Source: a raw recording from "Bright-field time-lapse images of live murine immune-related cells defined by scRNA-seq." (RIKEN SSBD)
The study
The depositors filmed single live mouse cells without labels, then isolated each with an automated cell picker and profiled it by single-cell RNA sequencing, which gave its type. One set covers three cell lines (T cell, leukemia, hematopoietic progenitor); the other covers primary blood CD4+ T, CD8+ T and B cells.

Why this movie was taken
It is one of many recordings collected to pair a cell's label-free appearance over time with its sequencing-defined type. This cell is assigned to the hematopoietic progenitor line; the three lines were apparently imaged as a mixture (inferred from the file name). Greyscale bright field, one focal plane, Nikon Ti2-E, 20x objective; brightness is optical contrast and depends on focus, not a reporter. 30 frames, 1 min apart, 0 to 29 min. The field is 32 x 32 µm, 0.08 µm per pixel as shown, enlarged 4x from 100 x 100 pixels; no frames averaged or dropped. The crop appears re-centred on the cell in each frame, so travel cannot be measured and neighbours or debris may shift with the crop. Any other cell in view is of unknown type. No treatment or stimulus is recorded; medium, temperature and substrate are unknown.

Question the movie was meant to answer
No specific question is recorded for this movie; what do the cell's outline, size and internal texture look like over 29 minutes, and do they change?

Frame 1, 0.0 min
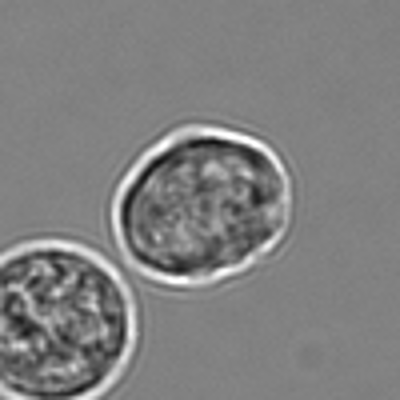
The target is a single blood progenitor-line cell, unlabelled, so its contrast comes from refractive index differences between membrane, cytoplasm, nucleus and organelles. In other work, such cells have a large nucleus within a thin shell of cytoplasm containing mitochondria and vesicles. A cortex of actin and myosin beneath the membrane sets their outline: even tension rounds a suspended cell, while local weakening or actin assembly lets the surface bulge or extend. The recording asks whether outline, size and texture hold or change over half an hour, before sequencing reveals cell type.

At the start the cell is intact, with a continuous, sharp border and no blebs or shrinkage to suggest dying. It measures roughly 14 by 12 µm and is not a sphere: one side is smoothly curved, while the opposite end is blunter, with a shallow indentation along its lower flank and a paler patch just inside the edge. This asymmetry suggests uneven cortical tension, perhaps early polarity, although one frame cannot separate that from a passing ruffle. Fine granules fill the interior, and no nuclear boundary can be traced confidently. The adjacent cell, of unknown type, is rounder and more coarsely textured, and lies very close, with no clear sign of adhesion.

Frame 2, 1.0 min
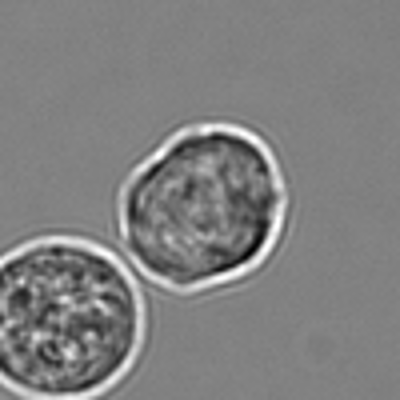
The progenitor cell is remodelling parts of its surface within a minute, so its outline is not a fixed resting shape. The indentation and pale patch at its blunter end are gone. That end is now fuller, with only a tiny nick, while the upper flank has become slightly concave and a blunt corner stands on the underside. These are local changes: the cell is still an oval of about 14 by 12 µm with its long axis in the same direction and its area nearly unchanged, so cytoplasm was probably redistributed rather than gained or lost. Locally shifting actomyosin tension would do this at such speed. A large turn in the plane of view is unlikely because the axis held, although a loosely attached cell tilting or rolling over could also present a different profile.

The gap to the neighbour has narrowed until their borders nearly touch, and the progenitor's facing side is straighter. This could be early contact or simply crowding; adhesion is not shown. Granules in both cells have changed pattern too much to match one by one, through organelle motion, rotation or a focus shift. The earlier hint of polarity at the blunt end now looks more like a passing ruffle.

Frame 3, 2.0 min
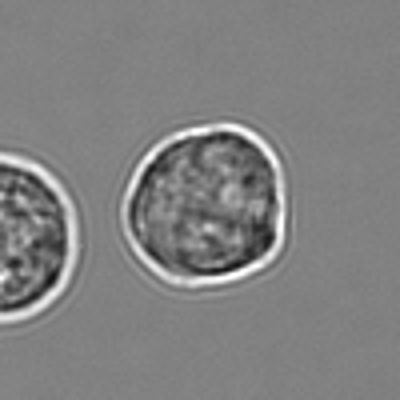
The two cells have separated, so their near-contact a minute ago was not a lasting adhesion. A gap of about 3 µm now lies between them, with no tether or drawn-out membrane, and neither border is distorted as it would probably be if a firm junction had been pulled apart. Their relative displacement is about 8 µm in one minute. Because the crop follows the target, either cell could have moved; passive drift or rolling seems more likely than crawling, since neither shows a clear leading edge.

The progenitor cell has also drawn in its long axis, going from an oval to a nearly round profile of about 13 by 12.5 µm with little change in area. Its upper concavity has largely filled out and its underside corner has rounded, while the side away from the neighbour has flattened above a new blunt corner. Local cortical tension is probably rising and relaxing in different places, though rotation could also bring different contours into profile. The granule pattern has changed again, which fits either explanation.

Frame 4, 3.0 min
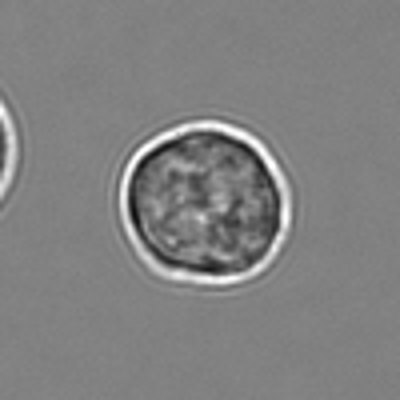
The progenitor cell is relaxing toward a rounder outline, and the distortions seen a minute ago did not persist. Its side away from the neighbour, flat at 2 minutes, now curves outward, and the blunt corner below it has rounded off. Only a shallow flattening remains on the underside. Size is nearly unchanged, about 13.5 by 13 µm, so there is no sign of swelling or shrinkage. Each irregularity so far has lasted only a minute or two, which fits a cortex whose tension fluctuates locally and then evens out, rather than a cell committing to a front and rear. Rolling remains possible, because the internal granules have again rearranged beyond matching.

The two cells have moved farther apart, from about 3 to 8 µm, and the neighbour has also shifted sideways, again by roughly 8 µm relative to the progenitor. Drift still seems likelier for the progenitor, which shows no leading edge; the neighbour is now mostly out of view, so its crawling cannot be excluded.

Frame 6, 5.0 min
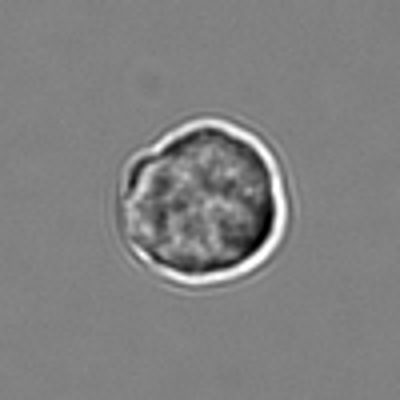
The progenitor cell's rounding at 3 minutes was only a pause: its cortex has become uneven again and now pushes out a small, local protrusion. By 4 minutes the outline was scalloped, with several shallow lobes around it. By 5 minutes most of these had smoothed out, leaving one lobe set off by a sharp notch on the side where the neighbour had been. A crescent about 1 µm deep and 3 to 4 µm long separates the lobe's outer edge from a second line inside it, and granules appear to be excluded.

This resembles a bleb, in which cytoplasmic pressure lifts membrane off the actin cortex and the old cortex stays behind as the inner line. A folded ruffle seen edge-on is the main alternative. Rolling is a weaker one here, because part of the granule pattern is recognisable at both 4 and 5 minutes with almost no turn, so the cell body stayed put while its edge changed. Just below the lobe, the border is faint, perhaps because the surface there is thin or tilted out of focus.

Overall size holds near 13 µm, so one small bulge does not suggest dying. The neighbour has left view, so contact is not sustaining this activity.

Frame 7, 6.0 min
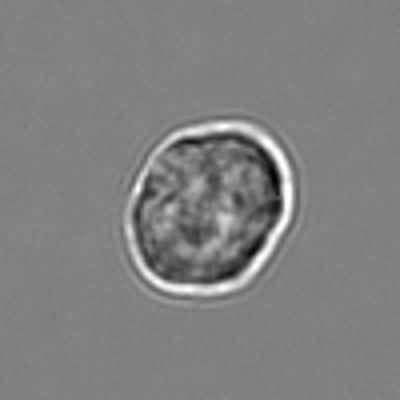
The progenitor cell has lost its bleb-like bulge within a minute, and its border is continuous again with no crescent, notch or inner line. Such quick disappearance fits a bleb being recaptured. In other cells, expansion stops after about 10 to 30 seconds, actin reassembles beneath the detached membrane, and the new cortex is pulled back over roughly one to two minutes, probably by myosin (PMC4632591). A ruffle folding away would look similar at this frame interval. The stretch of border that was faint now shows clearly, so the membrane there was probably tilted or out of focus rather than damaged.

The cell has not returned to a sphere. The flank near the former bulge is straighter and the opposite flank has flattened, leaving an oval about 14.5 by 12 µm. Cortical tension is probably uneven again. Rolling that exposes a longer profile is less likely over this minute, because the coarser interior pattern is still partly recognisable without a turn, though tilting is not excluded. Both ends are blunt, so no front or rear is evident.

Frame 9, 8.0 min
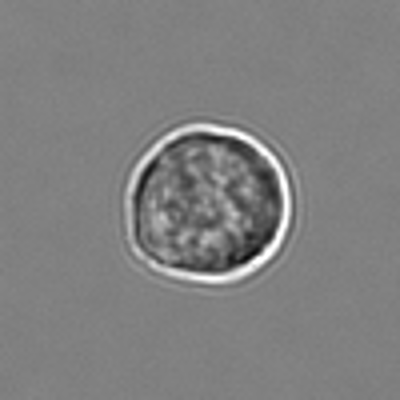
The progenitor cell has held its oval for another minute and then rounded up, so the shape at 6 minutes was not the start of stable polarity. At 7 minutes it was still about 14.5 by 12.5 µm, but its long axis had swung by about 35 degrees, and the border carried several small kinks between straight stretches. By 8 minutes these had largely smoothed into a rounder profile about 13 µm each way, leaving a slight dip at the top and a flattened side ending in a blunt corner.

The unevenness at 7 minutes resembles the scalloping at 4, and again it faded within about a minute. The kinks are very shallow, so they are weak evidence for tension varying across the whole cortex, as patches of actomyosin contract and relax. The swing of the axis could be redistributed tension or a slow turn of the cell. Two such bouts are too few to call a rhythm.

The projected area is slightly smaller, but a rounder or rotated cell could show that without losing volume. No bleb has reappeared, and the granules remain fine and dispersed, so nothing suggests dying.

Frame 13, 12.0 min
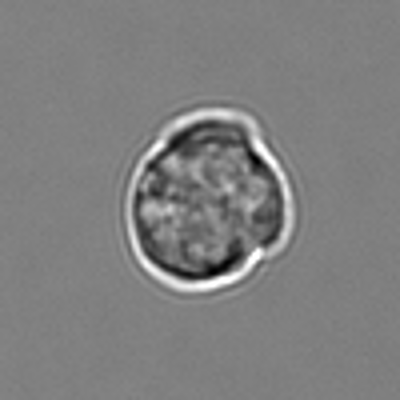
The progenitor cell is blebbing again, more strongly than at 5 minutes, so that bulge was not a one-off. From 9 to 11 minutes its cortex changed only modestly: blunt corners shifted around the edge, a shallow dip appeared on one flank, and a thin pale crescent formed along the underside.

Within the next minute, a broad cap about 7 to 8 µm wide and up to 2 µm deep rose at the top. A second lobe on the lower flank ends in a sharp notch. The cap is largely free of granules, and curved lines cross its base, as expected if pressurised cytoplasm lifted membrane off a cortex left behind. Overlapping folds of a ruffle could look similar.

The cell is now about 14.5 by 13 µm, its body still granular and its border continuous. Two lobes at separate sites suggest widespread cortical contractility rather than one stable front. Repeated blebbing can accompany motility or early death, but the cell shows no shrinkage or fragmentation.

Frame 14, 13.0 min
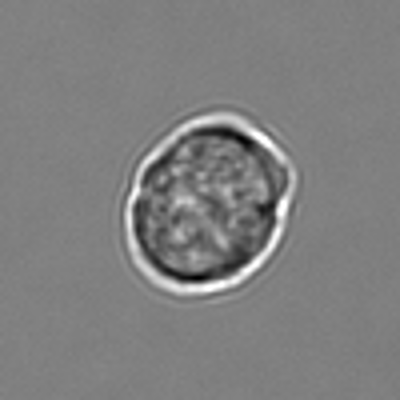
The progenitor cell has taken back most of its large bleb within a minute while keeping a smaller bulge at a different place on its edge, so the activity at 12 minutes did not build into a stable front. The granule-free cap and the lines across its base are gone, leaving a blunt corner at the top, and the sharp lower notch has smoothed out. Actin rebuilding under the lifted membrane, with myosin pulling it in, could do this, as after 5 minutes.

The remaining bulge, about 1 µm deep and 5 µm long, lies on the flank that carried the second lobe, between that lobe's position and the cap's. An inner line and few granules again suggest membrane separated from cortex. It could be a new bleb, a remnant of the cap or the lobe travelling along the edge, or either one carried round by rotation; one-minute sampling cannot tell.

The body has also drawn out into a clearer oval, about 14.5 by 12.5 µm, with its long axis swung by about 40 degrees. A slight kink on the opposite flank shows that unevenness remains widespread. Projected area is unchanged, and the dispersed granules and continuous border give no sign of shrinkage or fragmentation.

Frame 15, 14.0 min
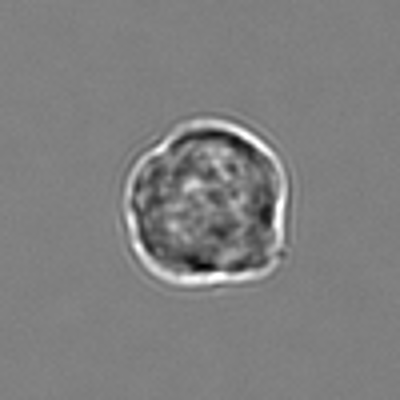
The progenitor cell has lost the flank bulge within a minute, and its cortex now pulls the outline inward at several places instead. The former bulge site is smoothly curved with no inner line. Below it the flank has flattened to slightly concave, ending in a blunt corner, and the underside has also flattened. On the opposite side, an indentation sets off a shallow, broad lobe that still contains granules, so it looks less like a freshly lifted bleb than the earlier cap. Patchy actomyosin contraction probably explains these changes together.

Rotation remains a real alternative: the opposite kink and perhaps the bulge could have shifted the same way around the edge, but by unequal amounts and with changed shapes, so rigid turning alone fits poorly.

The profile is more compact, about 12.5 by 13 µm, which could reflect bleb retraction or a different view rather than volume loss. At the new corner the border is faint beside a tiny spot, either a small projection or an attached particle; nothing indicates rupture.

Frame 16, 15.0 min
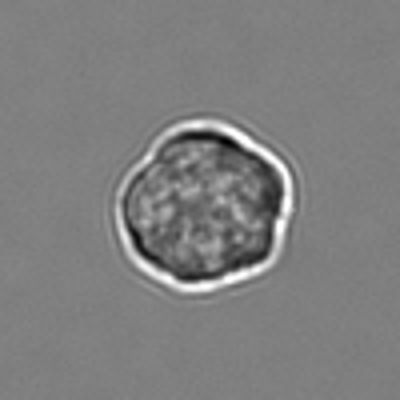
The progenitor cell is scalloped around most of its edge again, as at 4 and 7 minutes, so its cortex is probably contracting in several patches at once. The underside has gone from flat to a blunt central bulge between two straight stretches, and the upper flank has flattened above a rounded shoulder. The indentation on the opposite flank and the dip above the lower corner both remain close to their previous positions, so large in-plane turning is unlikely over this minute, although tilting is not excluded. The indentation may be the kink seen at 13 minutes, which would make it longer-lived than most earlier features.

No granule-free cap or inner line marks a new bleb. The cell has widened to about 13.5 to 14 µm each way, so its compactness at 14 minutes was not lasting shrinkage; spreading, tilt or slight defocus could each contribute. The border at the lower corner is now continuous and the spot beside it is gone, further evidence against rupture there.

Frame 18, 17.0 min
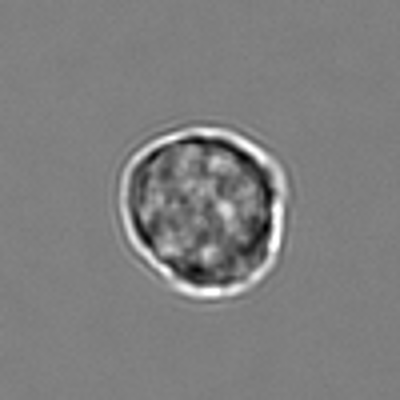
The progenitor cell has relaxed most of its scalloping and is probably raising another bleb on the lower flank, near the blunt corner that formed at 14 minutes. By 16 minutes the long-lived indentation on the opposite flank had faded to a slight dip, and by 17 it was gone, so it lasted a few minutes rather than marking a fixed site.

The lower corner went the other way. At 16 minutes two small notches bounded a low lobe with a faint line across its base. By 17 it is a smooth, fuller bulge up to about 2 µm deep, with a dark inner arc separating it from the granular body. That fits cytoplasm pushing membrane off an old cortex, though the lobe holds faint texture and could be a fold or a tilted view.

This site developed over two frames, slower than the earlier cap. The cell stays about 13.5 µm across with an unbroken border, without shrinkage or fragmentation.

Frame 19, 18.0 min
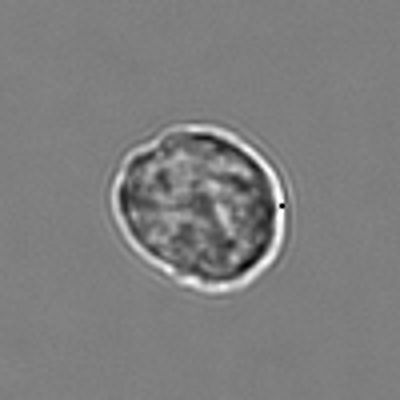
The progenitor cell has taken back its lower bulge within a minute, while the opposite upper flank has buckled inward. The inner arc that set off the bulge is gone, and the granular body again reaches a smooth border there. Cortex rebuilt under the lifted membrane and drawn in by myosin would do this, as after 5 and 12 minutes, though a fold flattening out is still possible.

The new indentation separates a shoulder from a low lobe at the top. Pale, finely textured cytoplasm fills the lobe without a clear inner line, so it may be an early bleb or simply surface left standing beside a contracted patch.

The cell is drawing out into a slanted oval, about 14 by 12 µm, along the same axis it already leaned toward a minute ago. That axis and a small kink on the underside both keep their places, so a large turn in the plane of view is unlikely. Tilting is not excluded, because most granules cannot be matched with confidence, although a bright spot near the centre may persist as a longer streak. The black dot on its border is probably a pixel artefact rather than a membrane hole.

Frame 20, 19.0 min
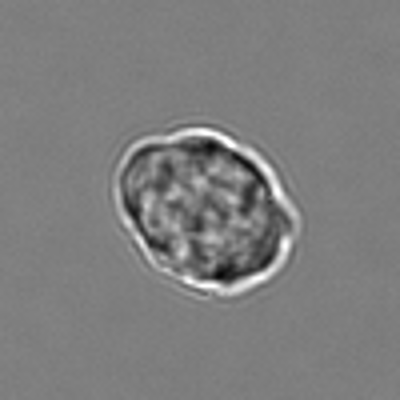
The progenitor cell has entered another bout of scalloping, and its cortex is now uneven around most of the edge, as at 4, 7 and 15 minutes. The top lobe persists but is now low and about 5 µm wide between two shallow dips, one new on the far side. It has not grown into a clear granule-free cap, so surface left standing between contracting patches now seems likelier than an early bleb.

The sharpest change is on the flank opposite the earlier shoulder, where a blunt point juts out about 1 µm. It encloses a granule-poor wedge with faint inner lines, and its border is dim just below the tip. This could be a small new bleb or a folded, tilted ruffle.

The cell has lengthened to about 15 by 12 µm, probably through redistribution or a changed view. The bright central structure can no longer be matched, so tilting remains possible. The black dot has vanished and no material has escaped, supporting an artefact over damage.

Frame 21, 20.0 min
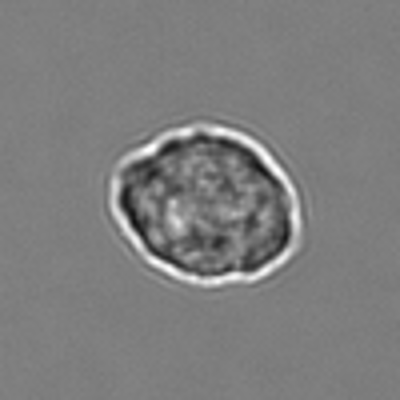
The progenitor cell has drawn back the blunt point on its flank within a minute, but it keeps its elongated shape. That flank is now a smooth curve with a continuous border where it had been dim, and the granule-poor wedge and inner lines are gone. Cortex contracting beneath a small bleb, or a ruffle flattening, would both fit.

The top lobe has merged into a broad dome as its far-side dip filled out. The other dip persists, slightly displaced beside a sharper shoulder corner, and a small underside nick probably continues the earlier kink. Both have shifted in the same sense around the edge, so slight rotation is possible, but turning alone would not erase the point and the far dip. The finest undulations have eased, yet the outline as a whole is about as uneven as a minute ago.

The cell is an oval of about 15.5 by 12.5 µm along nearly the same slanted axis since about 18 minutes. This makes the elongation longer-lived than most of the small bulges, and it could reflect a sustained difference in cortical tension between flanks and ends. Neither end has become a clear front. Its interior looks finer and lower in contrast, more likely from tilt or focus than from organelle loss, and its unbroken border and lack of shrinkage still argue against dying.

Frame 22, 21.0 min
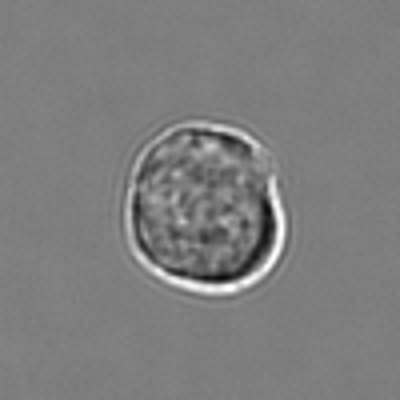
The progenitor cell has rounded up within a minute, smoothing away the shoulder corner, upper dip and underside nick together. Such a global change suggests that cortical tension has evened out around most of the edge, although a tilted or rolled cell could also show a shorter profile. The outline went from an oval about 15 by 13 µm to about 12.5 by 14 µm; the slightly smaller projected area need not mean lost volume.

One site remains irregular. On the upper flank, the border fades over about 3 µm, with pale, finely textured cytoplasm reaching a barely visible edge and a slight concavity just below. This could be a thin, low-contrast bleb or a tilted fold. Rupture is less likely because no material is escaping and earlier faint stretches recovered, but the next frames must test that.

The border and its inner dark band are heavier on the lower flank, probably because the cell is tilted, so that band is not clear evidence of a bleb.

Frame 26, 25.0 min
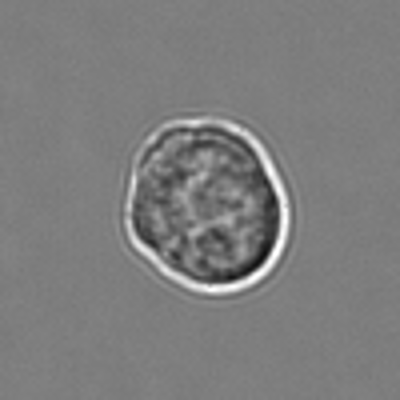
The progenitor cell has sealed off the doubt left at 21 minutes: its faint upper flank was a continuous border by 22 minutes and stayed so at 25, so rupture there is unlikely. Its cortex then kept alternating. The underside was notched and lobed at 22 minutes but smooth by 23, again within a minute.

By 24 minutes the lower flank, flattened at 23, had filled into a finely textured lobe about 3 µm deep behind an oblique inner line; by 25 it was flat to slightly concave again. A broad bleb that expanded and was pulled back by myosin would fit this order. However, the border was fainter overall at 24 minutes, so tilt or focus may have revealed surface folds instead.

A curved line now runs just inside the top border, perhaps a newly lifted membrane or a fold. The cell remains about 13 by 14 µm, without fragmentation or lasting shrinkage, and no site has become a stable front.

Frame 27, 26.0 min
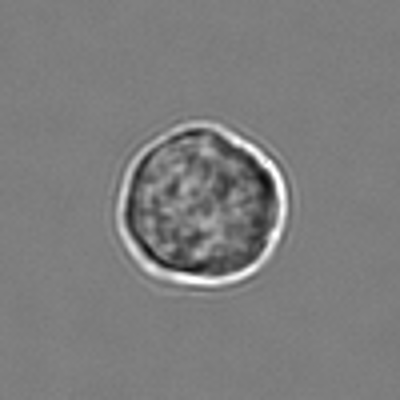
The progenitor cell has evened out most of its edge within a minute while its cortex draws in at a new place. The lower flank, flat to concave at 25 minutes, now bulges smoothly outward. On the opposite upper flank, the border has straightened into a shallow dip about 4 to 5 µm long between a blunt top corner and a shoulder. Local actomyosin contraction there, with relaxation on the other side, would explain both changes. Rolling could also bring a new profile into view, as the granules again cannot be matched.

The curved line inside the top border has gone without a bulge growing beyond it. This fits either a shallow bleb being recaptured or a fold flattening or leaving focus, so it adds little evidence for blebbing.

The cell is now about 13.5 by 13 µm, less elongated but with little change in area. Its continuous border and dispersed granules still show no sign of rupture or fragmentation.

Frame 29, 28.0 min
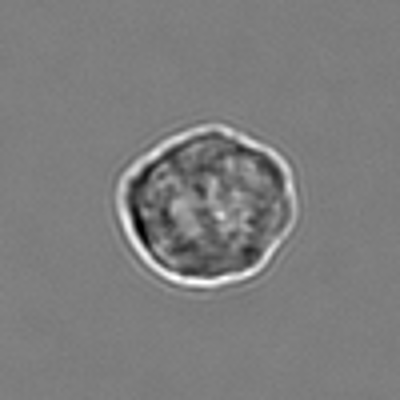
The progenitor cell has raised another small bleb-like bulge and only partly taken it back, while scalloping spread around its edge. At 27 minutes a bump about 1 µm high and 3 to 4 µm wide stood on the flank below the shoulder, its faint outer edge separated from a brighter line at its base. By 28 minutes that flank carries a broader, lower lobe behind a thin border, with flattening just below it. If these are the same structure, rebuilt cortex is probably drawing the membrane in more slowly than in the earlier one-minute retractions; a ruffle spreading out or a slight turn could look similar.

The opposite upper flank has also straightened between two blunt corners, giving a polygonal outline that suggests several contracting patches. A bright inner arc on the far flank at 27 minutes vanished without a bulge, so it may have been a fold or a tilt effect. The cell is now about 14.5 by 13 µm, somewhat wider, with its border unbroken and its interior still granular.

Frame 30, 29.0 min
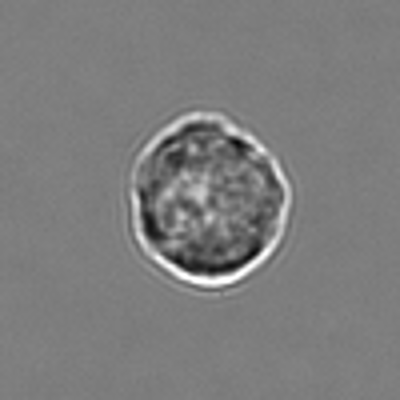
The progenitor cell has resorbed its flank lobe while its cortex becomes uneven elsewhere, so the recording ends with remodelling still under way. The lobe and the flattening below it are now one smooth curve ending in a blunt corner, completing the slower retraction suggested at 28 minutes. A low cap about 3 to 4 µm wide now stands at the top beside a notch, over a granule-poor band. It may be an early bleb, or surface left beside a contracting patch. On the opposite flank, the border is faint above a small kink, which could be a thin bulge or tilted membrane.

The long axis has turned by roughly a right angle, to about 12.5 by 14 µm, through redistributed tension or rolling. Over 29 minutes the cell showed repeated, mostly brief shape changes without a lasting front, sustained size change, rupture or fragmentation. This suggests an active, probably contractile cortex, but not what drives it or whether it distinguishes this cell type.

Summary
A rounded progenitor cell keeps its shape by balancing cytoplasmic pressure against a membrane-bound actomyosin cortex. This cell never settled into one outline. A neighbour of unknown type came near contact at 1 minute, separated by 2 without a visible tether, and was out of view by 4; remodelling continued without it. The edge was uneven in varying degree throughout, looking scalloped at about 4, 7, 15, 19 and 28 minutes and smoothest near 3, 8 to 10, 16 and 23. Bleb-like bulges appeared at 5, 12 (the largest cap, up to 2 µm deep), 13, 17 and 27 minutes, with a less certain one at 24. Most were gone a minute later; the 27-minute bulge took about two minutes. Known bleb biology offers a likely explanation: pressure lifts membrane from the cortex for 10 to 30 seconds, then actin rebuilds beneath it and the new cortex retracts over one to two minutes (PMC4632591). Rolling, folded ruffles and focus shifts could mimic parts of this, though rolling is unlikely for the 5-minute bulge. The whole cell also lengthened and rounded again, most persistently from about 18 to 20 minutes. No lasting front, sustained shrinkage, rupture or fragmentation appeared, and remodelling continued at 29 minutes.

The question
The movie answers this partly. Outline is answered best: it changes repeatedly, from an indented oval (0 minutes) to a smoother oval (6), scalloped (15), a slanted oval (18 to 20) and irregular again (29), with bleb-like bulges clearest at 5, 12 and 17. Size is steady: axes vary between about 12 and 15.5 µm, but projected area stays within several percent of its mean with no trend; volume cannot be measured from one focal plane. Texture stays granular throughout, but over most single minutes its pattern is no more alike than between distant times. It is partly retained from 4 to 6 and 9 to 10 minutes. Elsewhere organelle motion cannot be separated from rotation or focus. No nuclear boundary was traced confidently. These features do not by themselves identify the progenitor line: one T-cell-line cell from the same set had an equally uneven outline, though it kept its interior pattern better, and another progenitor-line cell carried a much larger lobe for about ten minutes.

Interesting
1. Bleb-like bulges form at different sites and retract within one to two minutes. This could mean weak membrane-cortex attachment or high contractility. I am moderately confident they are blebs. Membrane and F-actin labels imaged every few seconds should show membrane lifting before actin returns; myosin inhibition should reduce them.

2. Unevenness around much of the edge waxes and wanes, perhaps reflecting pulses of contractility across the cortex. I am confident that it varies, but not that it comes in separate bouts: 14 to 15 and 19 minutes stand out, whereas 7 and 28 are close to the cell's usual roughness. No rhythm is established. Fast 3D imaging of myosin, with a RhoA activity reporter, could separate pulses from rolling.

3. Two features outlasted most bulges. An indentation at 14 and 15 minutes, perhaps already a kink at 13, faded by 17, and an elongation along nearly the same axis held from about 18 to 20 before the cell rounded at 21. They might mark longer-lived differences in cortical tension. My confidence is low, because tilt could preserve or hide them. Tracking cortical myosin alongside a surface bead as a rotation marker would test this.

